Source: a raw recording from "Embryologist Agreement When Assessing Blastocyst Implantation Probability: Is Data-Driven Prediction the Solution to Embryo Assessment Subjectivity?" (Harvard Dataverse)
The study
Embryologists and a computer model graded videos of human IVF embryos for implantation probability, to examine how far such assessments agree. There are no treatment or control groups.

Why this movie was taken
It is one recording of the collection, not selected for any event, and may be uneventful. It shows one living human IVF embryo in a round culture microwell of a time-lapse incubator (EmbryoScope-type, inferred). Grey is label-free transmitted light at one focal plane, with no fluorescent marker; the large ring is the well wall. 479 frames, about 15.0 min apart (slightly uneven), run from 0.2 h to 120.0 h on the instrument's clock; frame 100 = 25.0 h, 200 = 50.1 h, 300 = 75.2 h, 400 = 100.2 h. Clock zero is inferred to be insemination. No stimulus is recorded; insemination method, culture conditions, pixel size, and this embryo's grade and outcome are not given. The movie comes from a compressed MP4, shrunk to 360 px, with corner labels blanked and no registration. Abrupt whole-field shifts in position, focus or brightness are probably instrumental. Structures outside the focal plane may be missed.

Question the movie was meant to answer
What visible changes does this embryo undergo over the recording, and when, that an observer could use to grade it?

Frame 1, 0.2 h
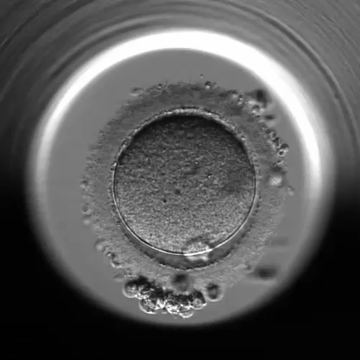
This is a single human egg at the very start of development, probably just inseminated or injected. The ooplasm is one large cell packed with mitochondria, membrane vesicles and stored maternal RNA and protein, and it must run the first cleavages largely on that stock. Around it the zona pellucida, a thick glycoprotein coat, holds the future blastomeres together, and leftover cumulus-corona cells still cling to its outer face in clumps.

In normal development, sperm entry sets off calcium oscillations, and the egg completes meiosis II and extrudes a second polar body. Two pronuclei then form, meet and break down before the first mitosis at about a day. Cleavages follow, then embryonic genome activation at around the 4- to 8-cell stage, compaction, and a fluid-filled blastocyst near day five. The recording tests whether, when and how evenly this embryo passes these steps, which is what graders score.

At 0.2 h the cell is undivided, with evenly granular cytoplasm and no visible pronucleus, as expected this early. A small body at the egg's edge, where the perivitelline space is widest, is probably the first polar body, which would mean a mature metaphase II egg. Fertilization itself cannot be confirmed yet.

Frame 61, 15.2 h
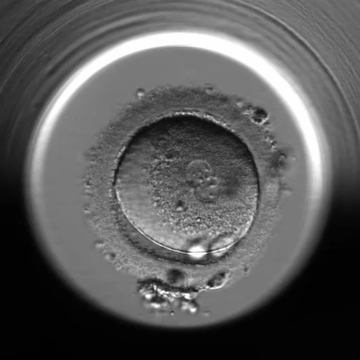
The egg has been fertilized and is now a two-pronuclear zygote. Between 3.7 and 4.2 h a second small body appears at the cortex close to the first, most likely the second polar body, which means meiosis II was completed and supports the earlier first polar body reading.

A faint pronucleus is visible off-centre by 10.2 h, and by about 11.5 h two lie pressed together. By 15.2 h the pair sits nearer the cell centre, with nucleolus precursor bodies gathered toward their shared border. In other work, sperm-centrosome microtubules and dynein bring pronuclei together, and chromatin clusters with the nucleoli at the interface, ready for the first spindle; that is probably happening here.

From about 11.5 h the granular cytoplasm also withdraws from the cortex on the side away from the pronuclei, leaving a clear, lopsided halo that is broad by 12.7 h. Mitochondria and other organelles are probably being carried inward along microtubules; in other human zygotes the halo also usually lies opposite the male pronucleus [PMC8620661]. The zygote has not yet cleaved.

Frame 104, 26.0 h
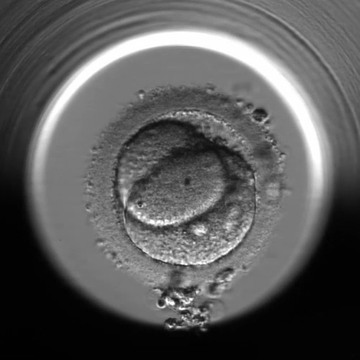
The zygote has completed its first mitosis and is now a cleaved embryo, most likely two-celled. The pronuclei stay paired with their nucleolus precursor bodies clustered at the shared border, are reduced to a faint trace at 22.8 h and are gone by about 23.0 h. This is pronuclear envelope breakdown, which frees both parental chromosome sets for spindle assembly, unseen here. The clear cortical halo narrows from about 20.8 h and is gone by 23.3 h, as organelles spread back through the cytoplasm. This probably reflects microtubule reorganization for mitosis and would help share mitochondria between daughters.

The cell then stays round and evenly granular for over two hours, flattens slightly on one side by 25.5 h, and shows two overlapping outlines by 25.8 h. Actomyosin probably pinched it in two within about one frame interval, a fast step after hours of slow preparation. The central lens is probably where two blastomeres overlap along a tilted division plane, since their outlines meet at its ends. A direct split into three cells is not excluded. A little granular material beside the cells at 26.0 h may be minor fragmentation.

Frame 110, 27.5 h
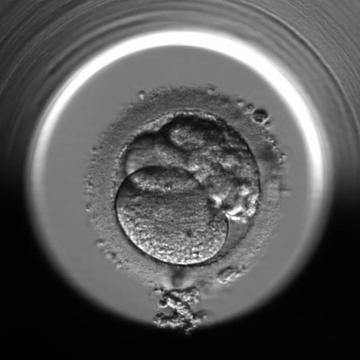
The embryo is fragmenting heavily just after first cleavage, so my "minor fragmentation" reading was too mild. Two overlapping blastomeres remain the best reading: their overlap shrinks steadily as they slide or turn apart, although a third cell hidden among the fragments is possible. One blastomere stays smooth and rounded, pulling back from the zona on one side. Beside the other, granular material becomes distinct vesicles by 26.3 h, which spread through 27.3 h. By 27.5 h that blastomere is lobed and its visible profile is much reduced.

Contractile actomyosin is probably driving blebs from a poorly anchored cortex, and some pinch off as cytoplasmic fragments. Rotation probably also brings existing fragments into focus, so one plane cannot give the volume lost. In other embryos, fragments can carry away mitochondria, stored RNA and sometimes chromosomes, or be partly reabsorbed. Extensive fragmentation and apparently unequal cells would lower most grades.

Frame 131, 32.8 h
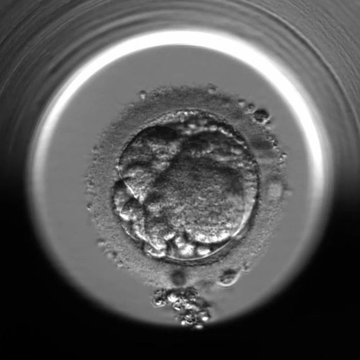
The embryo keeps fragmenting and rearranging, and its smooth blastomere, the more intact cell at 27.5 h, does not stay that way. Its rounded profile flattens and becomes grooved by 28.3 h. By 29.3 h the embryo shows several broad lobes. One lobe near the lower zona persists to 31.0 h, then gives way by 31.8 h to a cluster of small vesicles. By 32.8 h, fragments line the lower perivitelline space around one large granular cell, with a smaller lobed mass beside it.

Cortical actomyosin is probably still contracting unevenly, driving lobes out and pinching some off, while cells also roll and overlap. The lobes could instead be daughters of an abnormal early division. A second mitosis would be early only hours after the first, and no nuclei or clear cleavage furrows settle the count. Anucleate fragments cannot divide, so continued loss would leave the blastomeres less cytoplasm for later cleavages. Grading would worsen for fragmentation and asymmetry.

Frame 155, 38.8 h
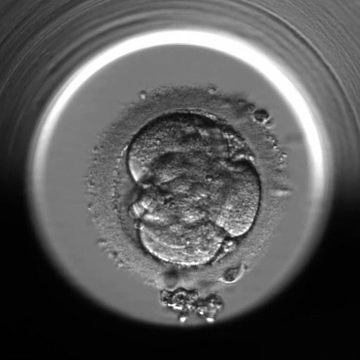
The embryo has very probably gone through its second round of cleavage, and now shows at least three large blastomeres, with a fourth likely in the overlapped centre. From about 35.3 to 36.6 h it is nearly still: one large granular cell dominates, and a smooth, organelle-poor crescent beside it, visible from 34.8 h, is probably the rim of another blastomere underneath, or cortex cleared of organelles as in the zygote before mitosis. Change is then abrupt. By 36.8 h the crescent has become a granular lobe set off by a notch, by 37.3 h a deep cleft parts an upper cell from the rest, and by 37.6 to 37.8 h four smooth, curved outlines cross one another. By 38.8 h three rounded profiles meet around the centre.

Spindle assembly and actomyosin furrows, both unseen, probably drove this change. About 11 h after the first cleavage, the timing fits a normal cell cycle and favours the two-cell reading over an early extra division; if so, both cells divided within about an hour of each other.

Fragments now occupy only small pockets between cells and along the zona. Some were probably reabsorbed, others displaced out of focus, so I overestimated lasting cytoplasmic loss. The apparent grade improves, though nuclei and exact cell number remain unresolved.

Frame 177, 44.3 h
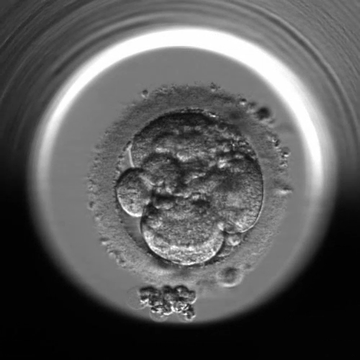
The embryo is probably in the interphase that follows second cleavage, with its large blastomeres settled and no clear new division. From 39.8 to 43.3 h the same three broad cells keep their places, and smooth outlines crossing between them support a fourth blastomere overlapped in the centre. DNA replication and regrowth of the nuclei would fit this pause, though no nucleus is resolved.

The main change is in a smaller rounded body in the gap between two large cells. It was already bulging there at about 38 h, breaks up into vesicles in view near 39.1 h, is rounded again by 39.8 h, enlarges to about 41.6 h, then keeps roughly its size. It is probably a large bleb or fragment pushed out by cortical contraction, or a small blastomere squeezed out of the overlap; only a nucleus would decide. The early come-and-go favours a bleb.

Between 43.6 and 44.1 h the body turns from smooth to granular, a second rounded lobe appears beside it, and other cell outlines change at the same moment. A small roll of the embryo or a focus shift probably revealed both features, so neither is good evidence of new growth. The granules do suggest organelle-bearing cytoplasm. The bodies make the embryo less even, tempering the improved grade I suggested.

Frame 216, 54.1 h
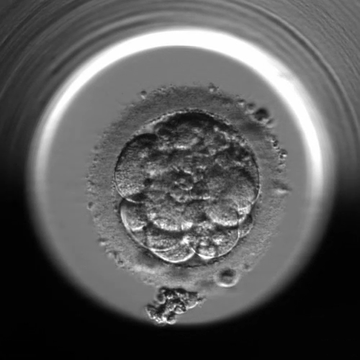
The embryo has very probably gone through its third cleavage round and now has roughly seven or more cells, though overlap and fragments prevent an exact count. The three large blastomeres hold their places until 47.6 h. By 49.3 h the upper and lower ones have been replaced by several smaller granular cells, while the large lateral cell persists until it too gives way to smaller profiles by 50.8 h. Spindles and actomyosin furrows are again unseen, but a start about 11 h after the second round fits a normal cycle, and the staggered divisions suggest mild asynchrony.

The small body beside them becomes lobed and vesicular by 47.6 h, then is lost in the reshuffling, which favours a bleb or fragment cluster. By 52.3 h, vesicles lie among the small lower cells, so fragmentation continues. Cell outlines stay distinct at 54.1 h, so compaction has not begun. In other human embryos, major genome activation occurs around this stage; nothing here reports it. A grader would credit the timing but mark down unevenness and fragments.

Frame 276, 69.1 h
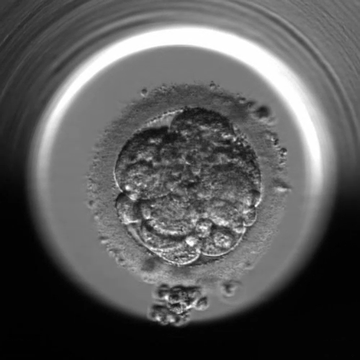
The embryo is mostly in a long interphase after third cleavage, then begins to change shape after 64.1 h. From 54.1 to 64.1 h the larger granular cells and the smaller rim cells or fragments keep much the same arrangement, with only slow shifts. In other human embryos the 8-cell stage is similarly long and overlaps major genome activation, so this pause is not in itself arrest.

Between 64.1 and 66.6 h the upper mass draws into a rounded lobe and a clear perivitelline gap opens beside it, partly persisting at 69.1 h. A small body that had enlarged there by 64.1 h is no longer seen. It may have been reabsorbed, or displaced out of focus. Mitotic rounding or cortical contraction could explain the lobe, but no furrow shows a fourth division.

Some inner borders look less distinct at 69.1 h, possibly from early cadherin-mediated adhesion, though overlap or focus could do this. Peripheral outlines remain scalloped, so compaction is not established. Persistent small bodies along the lower rim, probably mostly fragments, still weigh on the grade.

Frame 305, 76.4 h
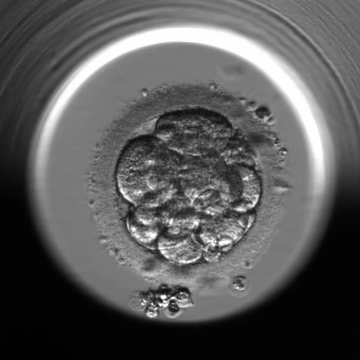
The embryo has probably entered its fourth round of cleavage, unevenly. Two large granular cells in its lower half round up and stand out from their neighbours by 72.9 h. By 73.9 h a separate rounded profile lies below one of them, and by 75.1 to 76.4 h several smaller cells occupy that half. Actomyosin furrows probably made these divisions, although cells also shift and overlap, so some profiles may only have been uncovered. The upper and lateral blastomeres stay large and undivided, suggesting asynchrony.

This comes about a day after the third round, so the long pause was not arrest of the whole embryo. The embryo probably has ten or more cells, though no nuclei confirm it.

Cell outlines are sharper and more scalloped at 76.4 h, weakening my suggestion of early adhesion at 69.1 h; in other embryos, mitotic rounding can temporarily loosen contacts. Some small lower-rim bodies are no longer distinct, but a vesicle cluster remains. A grader would note renewed cleavage, unequal cells and no compaction.

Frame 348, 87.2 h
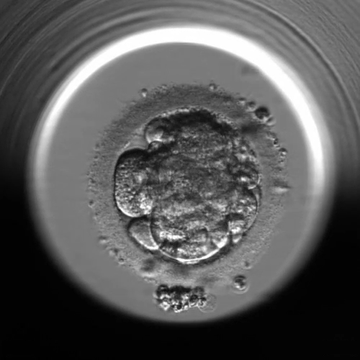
The embryo first finishes its uneven fourth round of cleavage, then probably compacts, but only partly, leaving some cells outside. Around 76.7 and 78.2 h the lower and central cells shuffle into smaller profiles. The two large undivided cells follow: the lateral one rounds up behind deep clefts by 81.4 to 81.9 h and is replaced within half an hour by a smaller, lobed profile, and by 82.7 to 83.4 h two outlines occupy the upper cell's place. These are probably mitotic rounding and division, though sliding under the mass could contribute.

Borders between central cells are still sharp at 84.4 h. They fade from about 85 h, and by 86.7 to 87.2 h most upper, central and lower cells form one granular mass, smooth along its lower edge. In other human embryos, rising cortical actomyosin tension at the cell-medium surface, with E-cadherin holding cells together, drives this change. Blurring across one plane could partly be overlap, but the smooth outer contour supports real adhesion.

By 87.2 h the remaining lateral cell is pressed against the zona behind a distinct cleft. A smooth, clear body below it and a smaller one above also stay outside, as do vesicles along the opposite rim. These are poorly adhering cells or fragments; in one small study most cells excluded from blastocysts had lost chromosomes [PMC5575028], untestable here. Graders would credit compaction but penalize exclusion.

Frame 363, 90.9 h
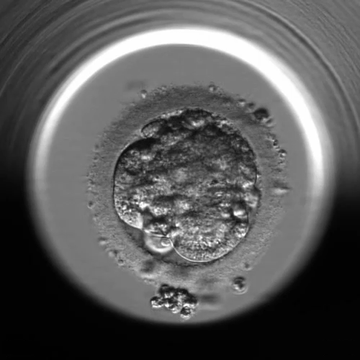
The embryo is still compacting, and it now draws in the large lateral cell. From 88.4 h this cell lengthens along the zona, and by 90.9 h its inner border has largely faded into the main mass, leaving shallower notches at its ends. Growing E-cadherin contacts and cortical tension probably flatten it against its neighbours, though overlap in one plane could mimic this. I was therefore too quick to class it as excluded.

Compaction is not steady. A groove sets off a broad lower lobe at 88.9 h, then softens by 90.9 h. Rolling of the mass, or mitotic rounding that briefly loosens contacts, could explain it; no furrow decides.

A small round inclusion in the lateral cell at 88.9 to 89.7 h is probably a vacuole, less likely a nucleus. The smooth, clear body below stays outside and rounds up, as do small bodies above, probably fragments or excluded cells. No blastocoel is visible. Graders would credit the fuller compaction while still marking down the excluded material.

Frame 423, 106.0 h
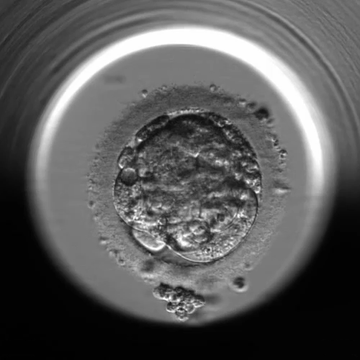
The embryo has become a compact morula with excluded material around it, and shows no clear blastocoel yet. Integration of the lateral cell was interrupted: it is more rounded by 93.4 h, and clefts at both its ends are distinct again at 95.9 h. Much of its border then fades by 98.4 h, and by 101.0 h the mass has a broadly smooth, rounded contour. Cadherin contacts and cortical tension probably won out over a temporary loosening, perhaps around mitosis.

By 103.5 h small cells or fragments fill the gap between this mass and the zona. The clear body below flattens into a lens, probably squeezed against the zona but still not incorporated. A smooth sphere in or beside the lateral cell could be a vacuole or engulfed fragment.

At 106.0 h curved outlines and a round profile appear in the lower lobe. Outer cells, pumping sodium so that water follows, might be starting a cavity there, but vacuoles or overlapping cells fit equally well. Many good-prognosis embryos are visibly cavitating by now, so graders would probably mark delay and exclusion.

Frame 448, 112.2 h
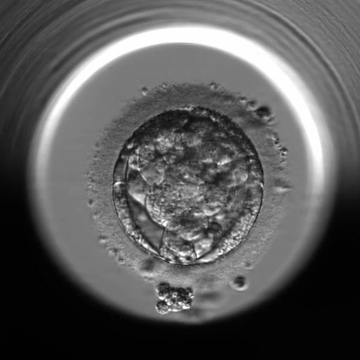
The embryo is cavitating and has become an early blastocyst. A clear wedge opens between outer and inner cells on one lower side by 109.0 h, and a second appears on the opposite side by 110.2 h. Both enlarge through 112.2 h, while the lower and lateral outer cells become a thin, curved rim against the zona, behaving as trophectoderm. In other mammalian embryos, Na⁺/K⁺-ATPase drives ion and water entry behind tight junctions; small fluid pockets then merge into one blastocoel. That is probably happening here, and persistent pockets imply a reasonably sealed epithelium.

Straight lines crossing the lower space are probably taut cell borders or strands not yet pulled apart. The large granular centre may include inner cell mass, but overlying trophectoderm prevents identification.

The embryo now nearly fills the zona, so peripheral bodies are flattened or hidden; the clear lens is no longer distinct, its fate unknown. Swelling is still slight. Graders would credit this late but real cavitation, softening my pessimism at 106.0 h.

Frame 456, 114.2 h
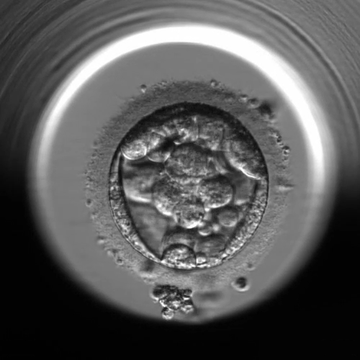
The blastocyst is expanding quickly as its fluid pockets probably merge into one blastocoel. By 113.0 h fluid spaces border both sides of the central mass, and the straight borders crossing the lower space at 112.2 h are gone, supporting taut contacts that were pulled apart. By 114.2 h the central mass has also lost its visible link to the lower wall, where a domed cell now bulges inward. The embryo widens by roughly 6%, beginning to stretch the zona. Continued ion pumping behind tight junctions probably builds the pressure that separates weaker contacts and flattens the lateral and lower trophectoderm.

The central cells, now distinct rounded lobes, may be a loose inner cell mass, but they could partly be trophectoderm seen face-on; thicker cells along the upper wall are another candidate. Small round bodies near the lower cavity wall are probably fragments or poorly adhering cells, perhaps trapped inside. Graders would credit expansion, but not yet a tight inner cell mass.

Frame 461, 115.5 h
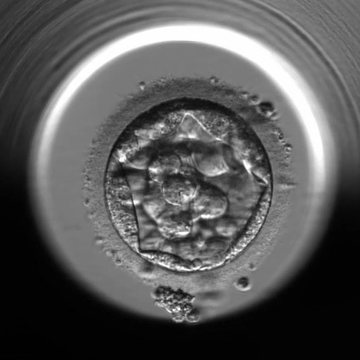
The blastocyst keeps expanding, adding roughly another 5% to its diameter in just over an hour, about 15% in volume if it swells evenly. Ion and water entry is probably still outpacing leakage, so the trophectoderm seal is holding. The pressure reshapes the wall: the domed lower cell flattens steadily and spreads, while a peaked fluid space opens between the upper wall cells from 114.7 h. Straight inner borders meeting at corners suggest a sheet under tension, anchored at cell junctions. One lateral trophectoderm region instead thickens after 115.0 h as its lower junction shifts, perhaps through contraction, early mitotic rounding or a tilt in view.

In the central mass, a large cell rounds up by 114.7 to 115.2 h, and two smaller rounded profiles occupy its place at 115.5 h. This is probably a division, although rolling could uncover a hidden cell. The opening upper wall now looks more like stretching trophectoderm, weakening it as an inner-cell-mass candidate. The central cells remain loose, limiting that part of the grade.

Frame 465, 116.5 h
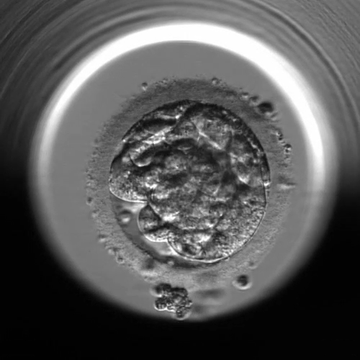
The blastocyst has collapsed: its blastocoel empties between 116.2 and 116.5 h, within a single frame interval, after hours of filling. Fluid probably escaped through a transient break in the trophectoderm's tight junctions, since ion pumping could not reverse so fast. The zona recoils by about 7% in width, supporting a release of pressure. The wall cells shorten and thicken around a dense, folded mass and pull away from the zona on one lower lateral side, where a small excluded body or fragment lies in the gap.

Until 116.2 h the embryo still widens by another 2%, while the loose central cells shift against that lateral wall and gather into a tighter cluster, now a better inner-cell-mass candidate. The wall there had thickened and bulged, so contraction or mitotic rounding might have weakened it, although the leak site is unseen. The seal I described as holding was therefore fragile. In other embryos, collapse is usually followed by re-expansion, and a meta-analysis links it to lower pregnancy and euploidy rates, though not clearly to live birth [PMC10546075].

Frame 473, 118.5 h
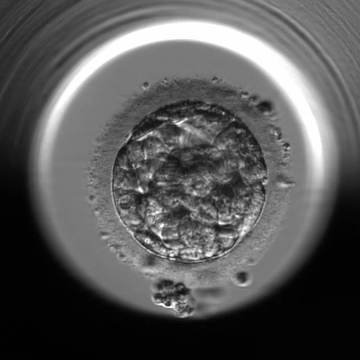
The collapsed blastocyst first tightens further, then re-expands, so its trophectoderm has probably resealed. By 116.7 h the folded wall begins to draw off the zona on its other lower side, and the deep notch between wall cells smooths out through 117.2 to 117.5 h. Pressure loss and continuing actomyosin contraction probably drive this rounding. From 117.7 h the gaps narrow, and by 118.5 h the embryo fills the zona again with a smooth outline. Part of that closure comes from the zona, which keeps recoiling by another 3% or so until about 118 h, but the cell mass itself also widens. Its pumps and junctions therefore probably still work, supporting a temporary leak rather than degeneration.

Fluid is probably returning as scattered pockets: clear, straight-edged spaces reopen under the upper wall by 118.2 h, and cell borders around the rim become distinct. No single large blastocoel has re-formed, and the zona is still about 10% narrower than before the collapse. The tighter cluster I favoured as inner cell mass cannot be traced through the folding, so that candidate is now uncertain. The small excluded body is no longer distinct, probably squeezed against the zona. Graders would credit recovery, but an inner-cell-mass grade remains unreliable.

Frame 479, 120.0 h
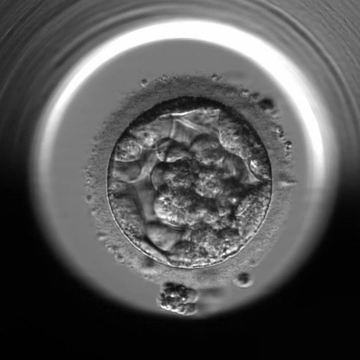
The blastocyst keeps re-expanding, widening by about 6-7% from 118.5 to 120.0 h, so its trophectoderm is sealed well enough for ion and water entry to outpace leakage. Fluid first collects in separate pockets: the upper space enlarges, a channel opens along one lateral wall from about 119.0 h, and spaces open at the opposite wall and below. Wall and central cells separate over a growing part of the rim, while straight or curved borders still cross the fluid. These are probably cell contacts under tension, as before the collapse, and a single open blastocoel is not yet established.

The central cluster is distinct again, as rounded, loosely packed lobes still joined to the wall on the lower side. It remains the best inner-cell-mass candidate, although face-on trophectoderm or poorly adhering cells could contribute. The wall shows a few large, uneven cells.

The recording ends with a recovering blastocyst: graders would credit repair and expansion, but probably mark down the history of fragmentation, late cavitation, and loose cell organization. Implantation cannot be judged here.

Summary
The embryo builds itself by dividing stored egg cytoplasm, binding the cells together, and then using the outer cells as a pumping epithelium. The egg showed a probable second polar body by 4.2 h and two pronuclei by about 11.5 h, which disappeared by 23.0 h. First cleavage followed between 25.5 and 25.8 h, with heavy fragmentation at 27.5 h that was much less visible by 38.8 h. Second cleavage probably ran from 36.6 to 38.8 h and the third from about 48 to 51 h. After nearly a day's pause, an uneven fourth round ran from about 72.9 h until the last two large cells probably divided at about 82 to 83 h. Compaction started at about 85 h, faltered around one lateral cell, and gave a smoother morula by 101.0 h, with some material excluded. Fluid pockets were clear by 109.0 to 110.2 h and the blastocyst expanded, collapsed between 116.2 and 116.5 h, then refilled a recoiled zona by 118.5 h and kept growing to 120.0 h. Ion pumping, tight junctions, cadherin and actomyosin probably drive these steps, as known from other embryos; none was imaged.

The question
The movie answers this partly. Several gradable changes are clear: two pronuclei (about 11.5 to 22.8 h), their loss by 23.0 h, first cleavage by 25.8 h, fragmentation at 27.5 h, the start of second cleavage by 36.8 h, cavitation from 109.0 h, and expansion, collapse and recovery from 113.0 to 120.0 h. Later cleavage times, uneven cells (76.4 h), compaction (about 85 to 101.0 h) and exclusion (103.5 h) are visible but less certain, because cells overlap in one focal plane and nuclei are unresolved. Exact cell numbers, true fragment volume and inner-cell-mass quality remain unresolved; the loose central cluster at 114.2 and 120.0 h is only a candidate. No grade or implantation outcome can be inferred.

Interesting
First, the trophectoderm collapsed within one frame interval, yet the embryo refilled the zona about two hours later, although that zona was by then about 10% narrower. The lateral wall had thickened and bulged beforehand, so mitotic rounding or contraction may have opened a junction. Collapse and recovery are near certain; the cause is a guess. Live imaging of junctions, chromatin and myosin, with a fluid tracer, could locate the leak.

Second, most fragments seen at 27.5 to 32.8 h were no longer apparent at 38.8 h. Blastomeres may have reabsorbed them, recovering cytoplasm, but rotation out of focus is equally possible. My confidence in reabsorption is low to moderate; membrane-labelled volumetric imaging would measure it.

Third, one lateral cell flattened into the compacting mass by 90.9 h, rounded up at 93.4 to 95.9 h, and largely merged again by 98.4 h. Adhesion may loosen reversibly around mitosis. The shape change is fairly secure, its cause uncertain. Imaging E-cadherin, myosin and chromatin together would test this, and single-cell sequencing could test whether the cell is aneuploid.

